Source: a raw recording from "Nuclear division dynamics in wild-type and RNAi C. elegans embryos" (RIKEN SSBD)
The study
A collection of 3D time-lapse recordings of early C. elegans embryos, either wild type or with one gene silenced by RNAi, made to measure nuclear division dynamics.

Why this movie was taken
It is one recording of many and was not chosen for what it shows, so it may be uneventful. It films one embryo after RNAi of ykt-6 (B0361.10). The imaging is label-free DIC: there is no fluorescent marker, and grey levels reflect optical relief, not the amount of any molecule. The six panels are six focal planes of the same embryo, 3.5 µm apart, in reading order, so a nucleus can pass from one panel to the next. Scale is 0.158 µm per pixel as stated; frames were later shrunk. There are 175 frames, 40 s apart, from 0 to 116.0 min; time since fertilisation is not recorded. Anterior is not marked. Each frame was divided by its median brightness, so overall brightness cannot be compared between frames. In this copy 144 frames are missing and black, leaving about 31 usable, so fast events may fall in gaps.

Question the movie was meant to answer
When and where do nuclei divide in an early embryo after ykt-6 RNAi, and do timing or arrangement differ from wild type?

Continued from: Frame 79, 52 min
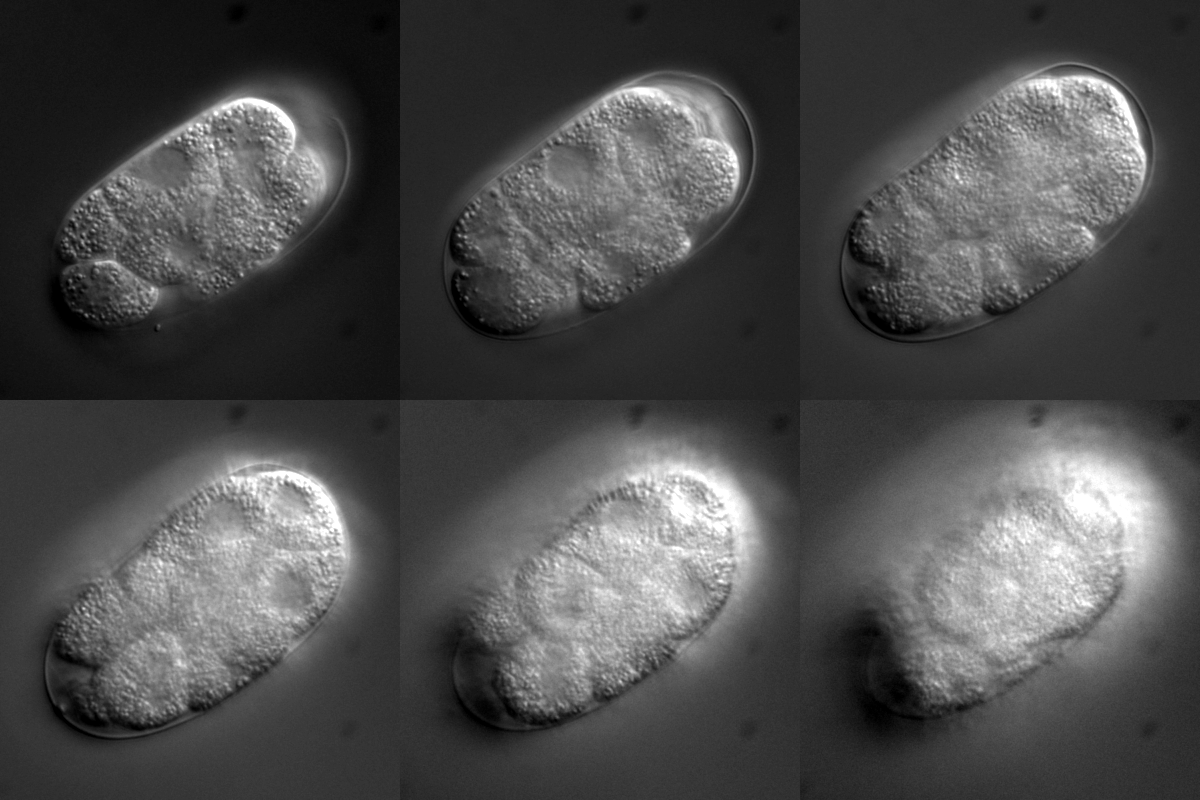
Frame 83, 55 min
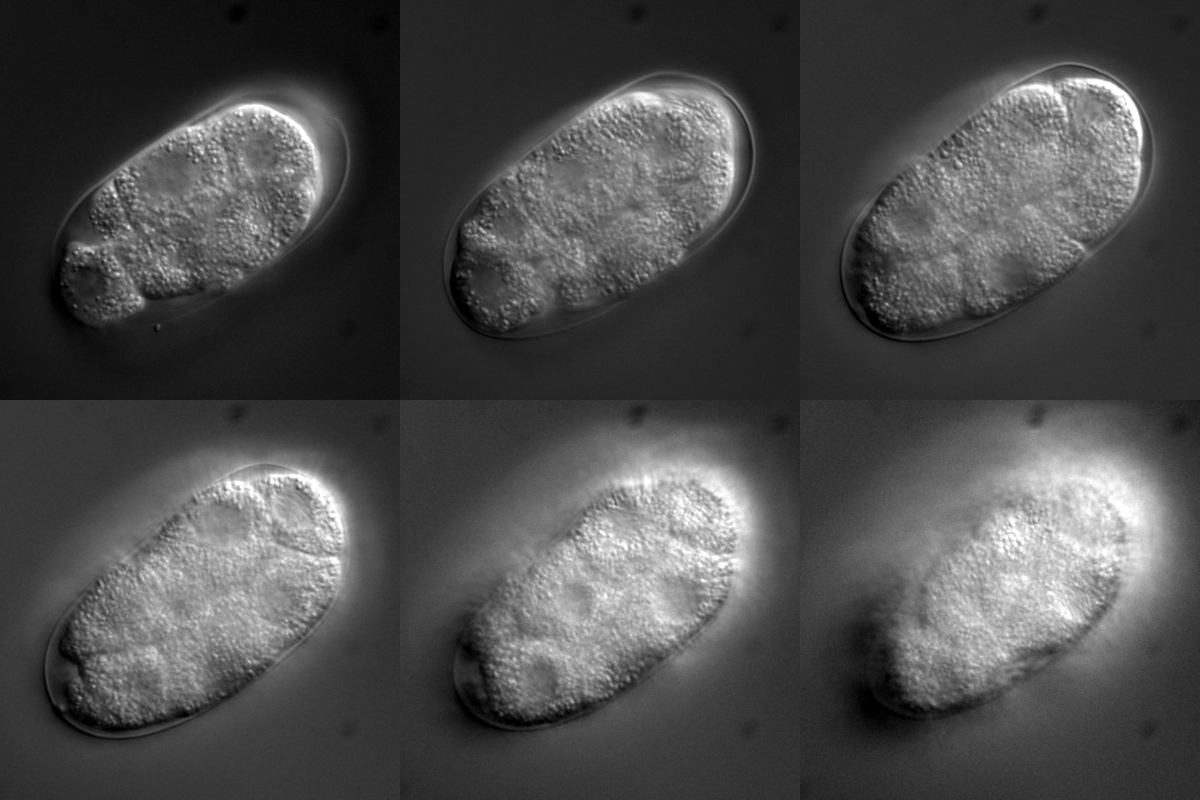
The AB descendants have probably left mitosis and returned to interphase, leaving the embryo at about twelve cells. Granule-free areas that were broad or absent at 52 min are now compact, round nuclei. One has appeared in the rounded cell at the anterior pole, another in a deep anterior cell, and a third has replaced a wide, soft area behind it. Re-formed envelopes and shrinking centrosomal asters would explain this, supporting the earlier reading of a near-synchronous AB division.

One cell runs the other way: a shallow mid-length cell on the presumed ventral flank had a large, crisp nucleus at 52 min and now has a broad, soft clear area, as expected of mitotic entry. Its place suggests MS, which in wild type divides soon after this AB round.

The shallow posterior cell has a round nucleus and its cleft has smoothed out, so it may have divided and relaxed, though repacking or movement in depth could do the same. At the posterior pole, a small nucleated cell has clear borders through the middle planes, making it a better P3 candidate. Distinct nuclei within clear borders give no sign of failed cytokinesis after *ykt-6* RNAi.

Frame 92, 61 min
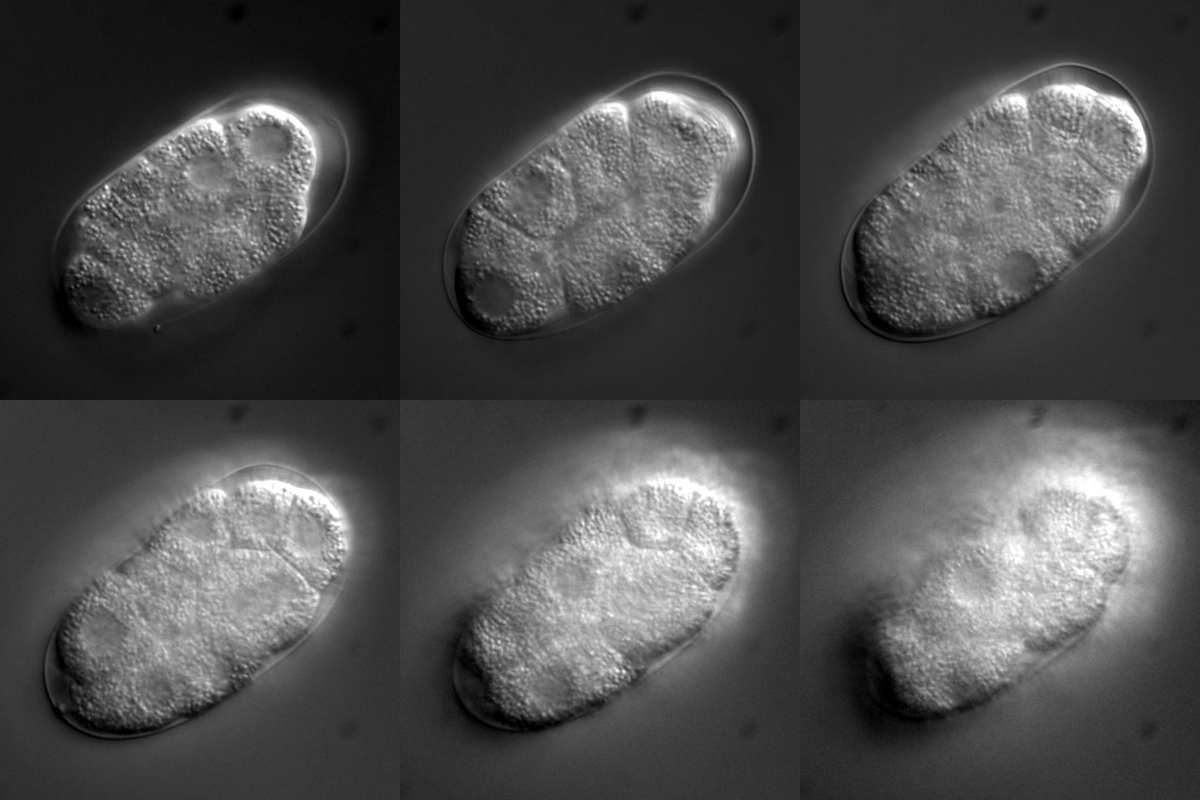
MS has probably divided, and perhaps E with it, while most other cells are in interphase. At 55 min the shallow ventral cell in MS's place held a soft clear area stretched along the long axis; two round nuclei now lie one ahead of the other in its stead, as expected of an MS division along that axis. Just behind and deeper, the clear area in E's place was also broad at 55 min and has given way to a smaller nucleus with a possible sister behind it, so E may have divided too. Chromosome separation fell in the gap.

Elsewhere a flank cell's nucleus has sharpened from a diffuse clear area, probably as it grew after envelope re-formation. The bulging shallow cell at the anterior pole has settled against its neighbours, and fine straight borders have appeared, as expected when mitotic tension falls and adhesion spreads contacts. New borders in the middle and deep planes outline small cells at the posterior end, probably P2 descendants or AB neighbours. Just anterior to them, one cell holds a broad, elongated, soft clear area, perhaps a sign of mitotic entry. Nuclei remain within clear borders where these are visible, so no *ykt-6* cytokinesis defect is evident.

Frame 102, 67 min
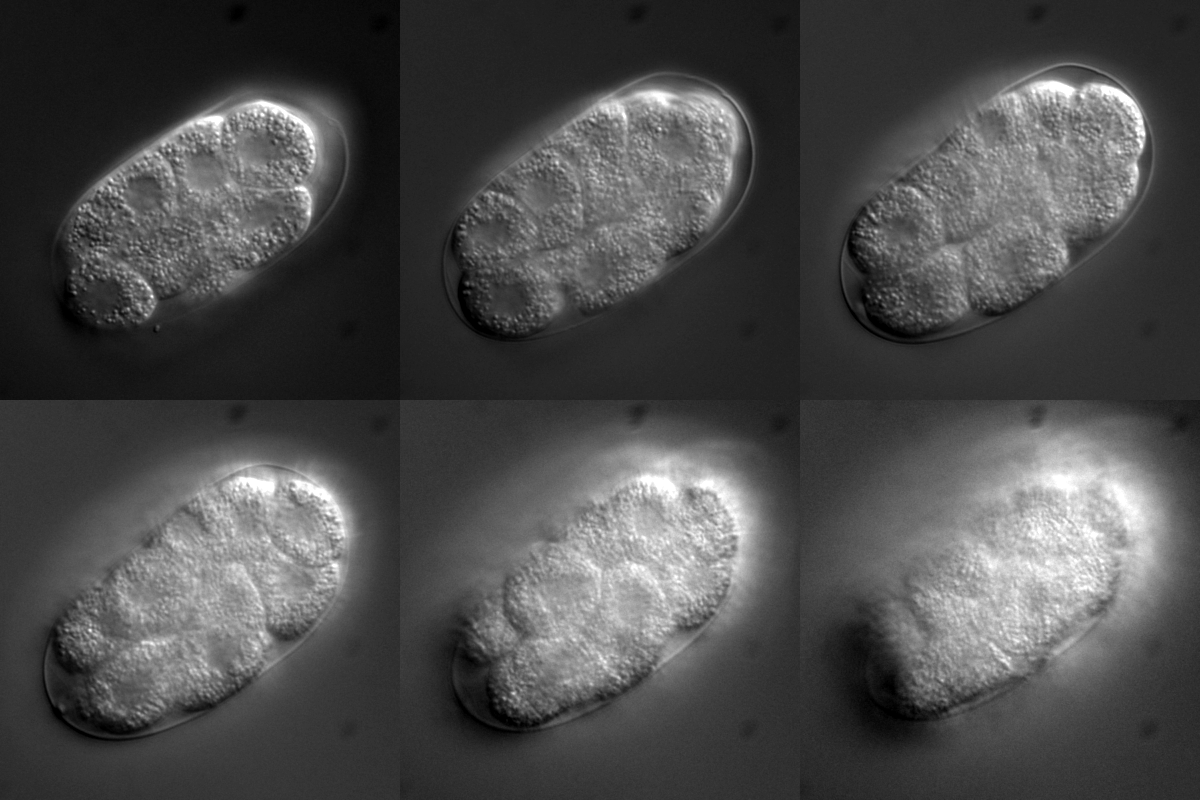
The embryo has entered another round of division: some cells have probably divided since 61 min, while others are rounding up and may be preparing to. The deep cell whose clear area was broad and elongated now appears to be two, with a new curved border between nucleus-bearing areas, supporting the earlier suspicion of mitosis.

At the anterior end, the shallowest cell has become nearly spherical and its clear centre has lost its crisp edge. Beneath it, two round cells with soft clear centres now face each other across a deep cleft; nuclei were already present on both sides at 61 min, so this is more likely rounding than a finished division. Such rounding, driven in other cells by rising cortical actomyosin tension, would explain the deeper clefts across the surface. A shallow posterior cell, by contrast, keeps a round nucleus.

This comes about 15 min after the last AB round, a near-wild-type interval. Several nuclei on the presumed ventral flank stay distinct, as expected if MS and E daughters, recently born, are out of step. No cytokinesis failure is evident after *ykt-6* RNAi.

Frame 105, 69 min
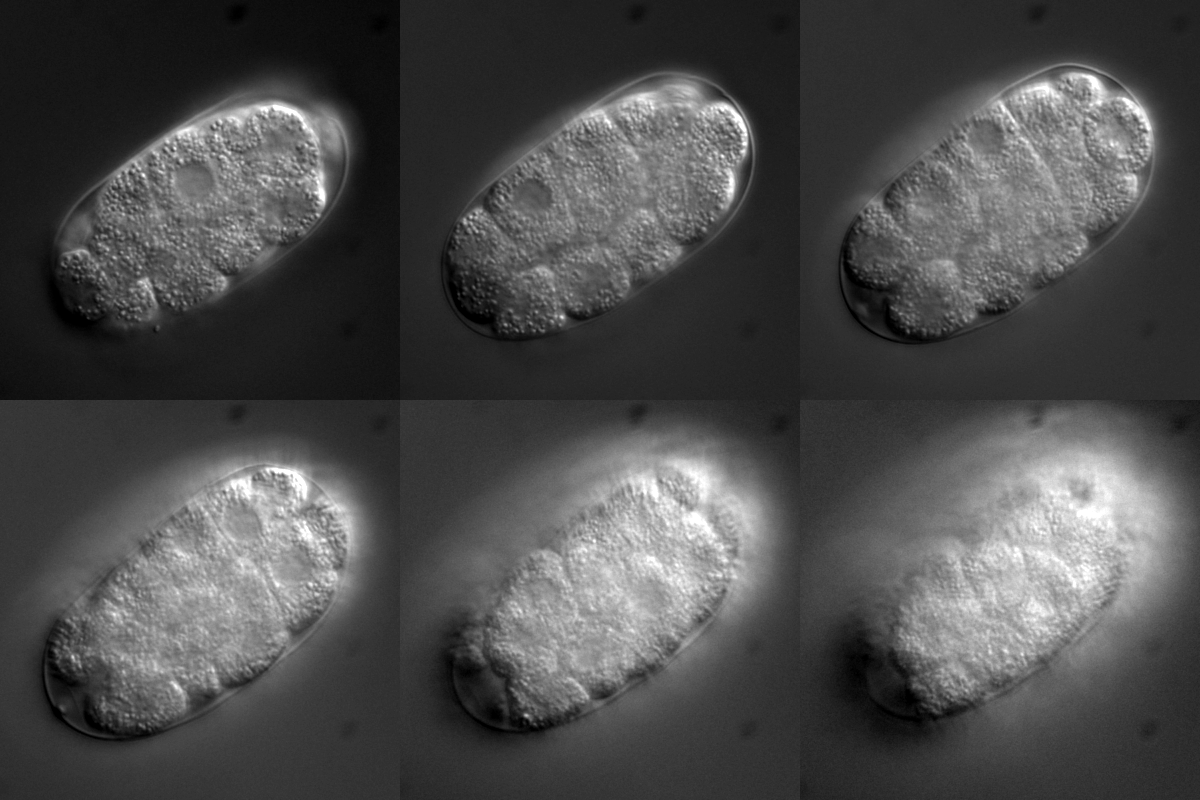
The embryo is completing much of the division round that was starting at 67 min, with mitosis and cytokinesis running together in many cells. The shallow, nearly spherical cell has given way to two smaller lobes separated by a cleft. The two round cells with soft clear centres beneath it have also been replaced by smaller, more uniformly granular profiles with new clefts. These changes support the earlier mitotic reading, although individual sister pairs cannot be proved without the intervening steps. At the opposite end, small cells with rounder nuclei and fine, straight borders now lie where broad, soft clear areas were, as expected when envelopes re-form after division.

Along one flank, a few larger cells keep crisp, round nuclei and so are out of step. They probably belong to slower non-AB lineages, though identity is uncertain. In wild type, near-synchronous AB divisions take the embryo toward about 24 cells; a similar step is likely here, but I cannot count it. The new clefts argue against widespread furrow failure after *ykt-6* RNAi, although their full closure remains unconfirmed.

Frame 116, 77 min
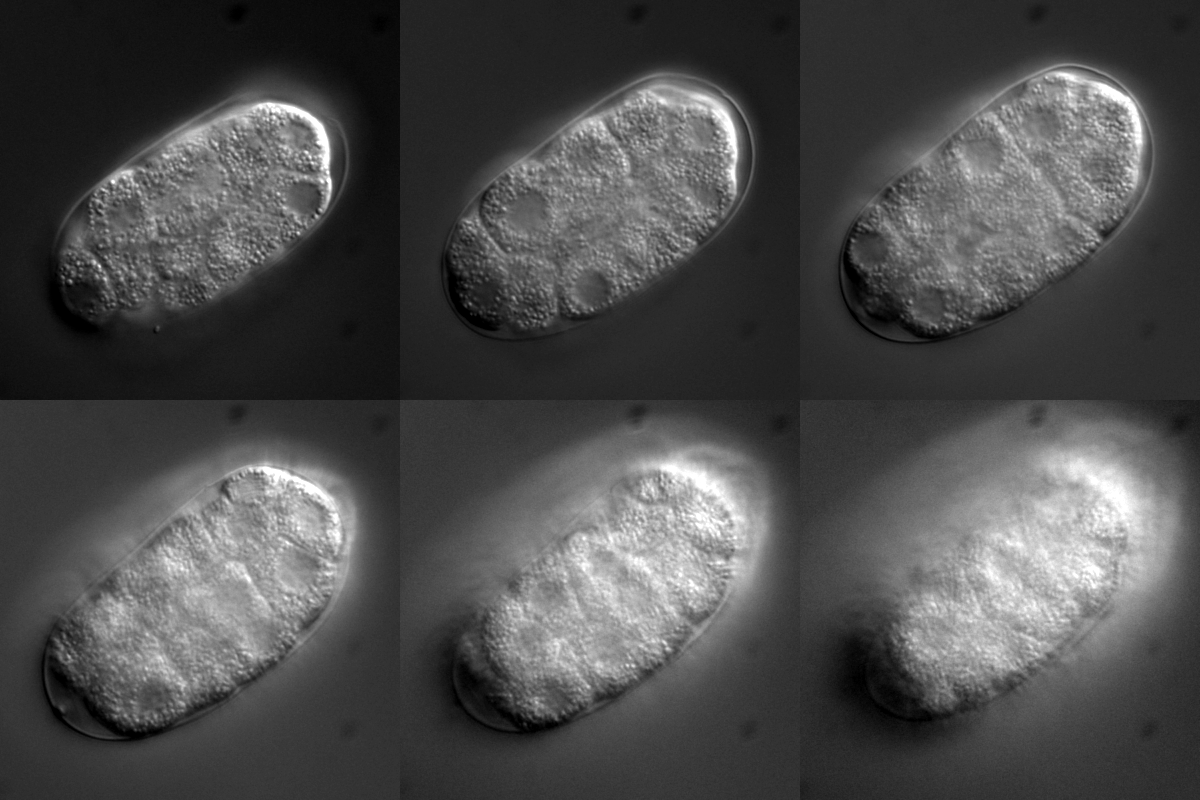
The embryo has probably moved from the division round into interphase. At 69 min the dividing cells were mostly uniformly granular lobes between deep clefts. Soft clear areas then returned, and these have now become rounder, better-defined nuclei at both ends and along the flank opposite the slower cells. Envelope re-formation and nuclear growth would explain this, and the continuous borders around several nucleated cells support completed furrows. The clefts have shallowed and the surface has smoothed, as expected when cortical tension falls and adhesion spreads the contacts.

The larger, out-of-step ventral cells are of two kinds. The most superficial one, whose nucleus was crisp, now has a diffuse clear area; its neighbour has rounded up around a broad nucleus. Lying where MS divided, they are probably MS daughters nearing mitosis, about 20 min into a cycle that takes 22–24 min in wild type (PMC4152275). Just behind and deeper, two cells sharing a straight border at the ventral surface keep crisp nuclei. Their place and slow pace make them candidate E daughters, with nuclei about 6 and 8 µm beneath the eggshell. Division followed by re-formed nuclei gives no sign of cell-cycle arrest after *ykt-6* RNAi.

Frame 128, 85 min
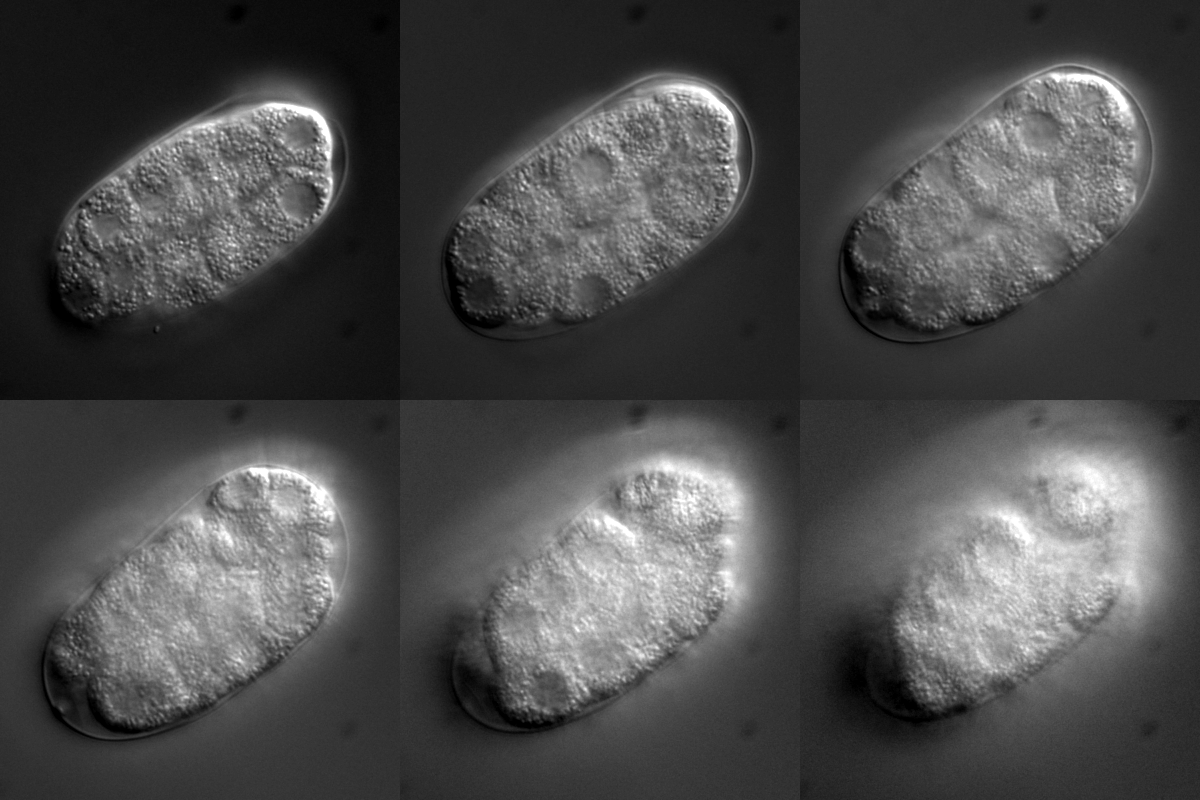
The slower ventral cells are following different programmes while most AB descendants stay in interphase. The large flank cell with the broad nucleus is no longer recognisable; smaller or more granular profiles lie there, with new borders nearby, so this probable MS daughter has probably divided. The candidate E daughters just behind keep large, crisp nuclei, as expected from their cycle of about 40–42 min (PMC4152275). The nucleus of the anterior one has moved inward, from about 6 to 9 µm beneath the ventral eggshell, while its partner stays near 8 µm. This could be the start of ingression; in wild type, Ea and Ep internalise from the ventral side from the 26-cell stage (PMC3583717).

A wide cleft has also broken the deepest planes at the posterior end, with one rounded cell standing apart and a nucleated cell bulging opposite. It lies deeper than the candidate E daughters and does not open over them, so rounding or repacking of posterior neighbours explains it at least as well as gastrulation.

Several anterior and posterior nuclei remain round and distinct, so the next AB round has not clearly begun, compatible with wild-type cycle lengthening. No *ykt-6* defect is evident.

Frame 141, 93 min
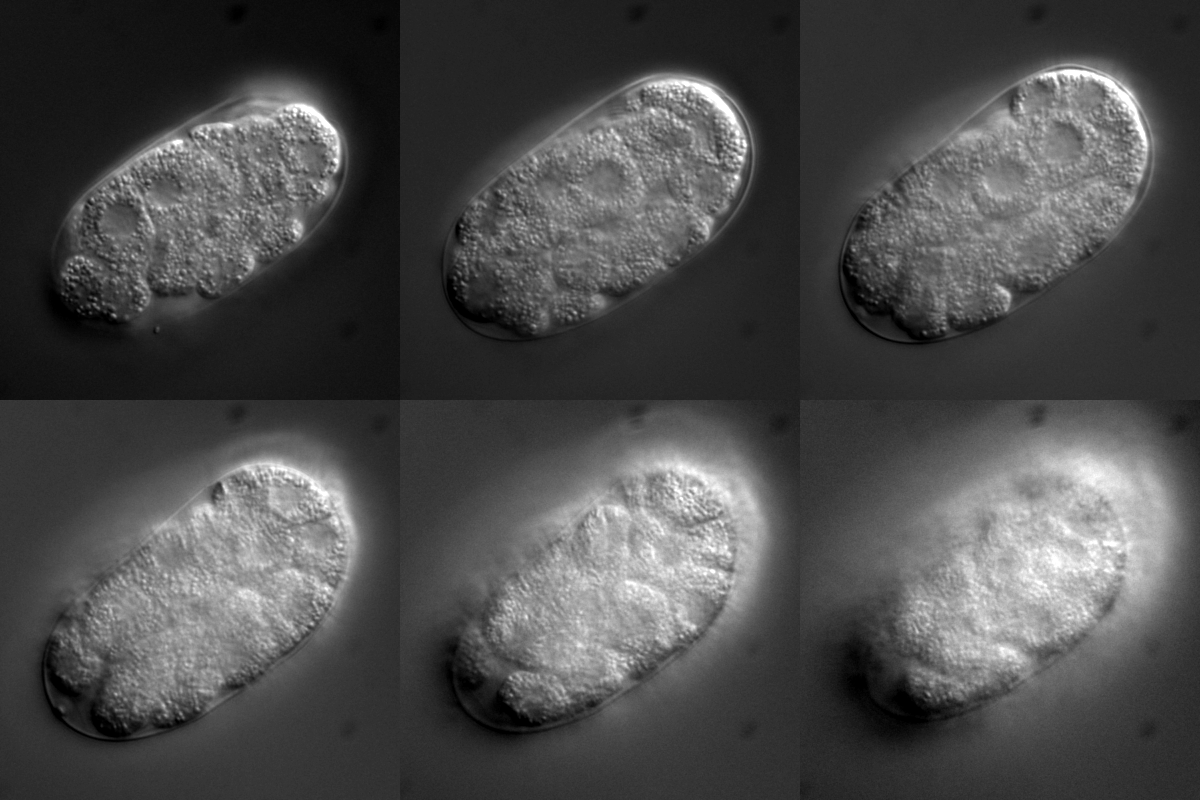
The AB descendants have probably entered their next near-synchronous division, about 24 min after the last and near the lengthening wild-type cycle. Enlarged nuclei still filled the anterior end and dorsal flank at 91 min; by 93 min these cells were granular, rounded lobes separated by clefts, with only soft clear areas inside. Envelope breakdown and spindle assembly would explain so abrupt a loss, while rising cortical tension could explain the lobing. Some furrows may have begun.

Meanwhile two ventral cells, the candidate E daughters, are sinking into the embryo. Their nuclei stay large and crisp side by side and have moved from about 8–9 µm to 11–12 µm beneath the eggshell since 85 min, in the same focal planes, so this is not simple rolling. A small rounded cell now lies between the posterior one and the eggshell. In wild type, Ea and Ep ingress with apical actomyosin flow while neighbours extend over them (PMC3583717); that mechanism probably acts here, though DIC cannot show myosin. The deep posterior cleft had filled by 91 min, before most AB nuclei disappeared.

A shallow ventral pair also keeps crisp nuclei. Lineage-specific timing and the start of endoderm internalisation appear preserved, with no *ykt-6* defect evident.

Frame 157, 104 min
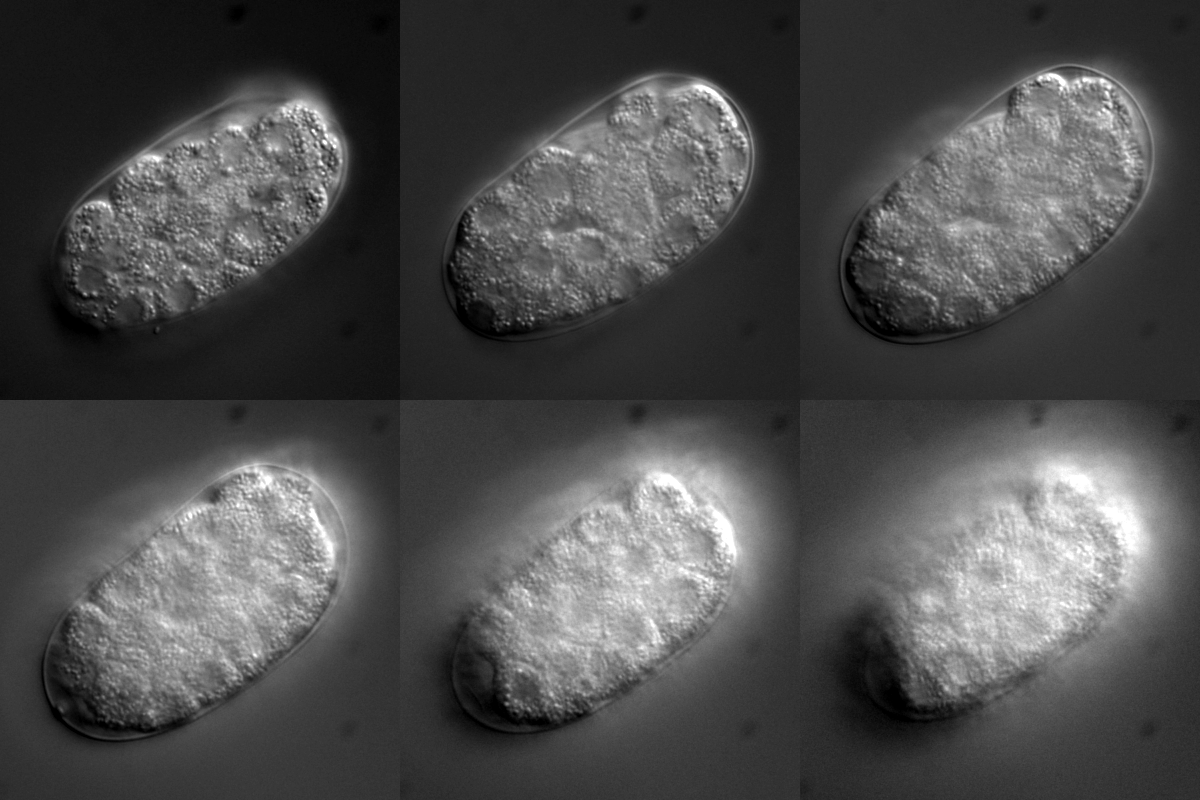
The AB descendants have most likely finished the division that was under way at 93 min and returned to interphase as smaller cells. Many small, nucleus-like clear areas, each ringed by yolk granules, now crowd the shallowest plane. Round clear centres with curved borders have also replaced the granular lobes at the anterior end. This supports the earlier mitotic reading and argues against widespread furrow failure. The anterior and dorsal clefts have closed as those cells spread back against the eggshell, probably through falling cortical tension.

The candidate E daughters kept crisp nuclei through 97 min, when both lay about 13 µm beneath the ventral eggshell with other cells over them, so they appear to have ingressed. By 104 min their nuclei are no longer recognisable and the cytoplasm there is mostly granular. Division inside the embryo is the likeliest reason: wild-type Ea and Ep divide about 19 min after the MS daughters (PMC4152275), here probably around 80 min. The shallow ventral pair has also lost its crisp nuclei. The ventral indentation near where they sank has widened beside a rounded posterior cell, as expected if the surface has not yet closed over them, though rounding alone could contribute. Smaller cells with re-formed nuclei give no evidence of arrest after *ykt-6* RNAi.

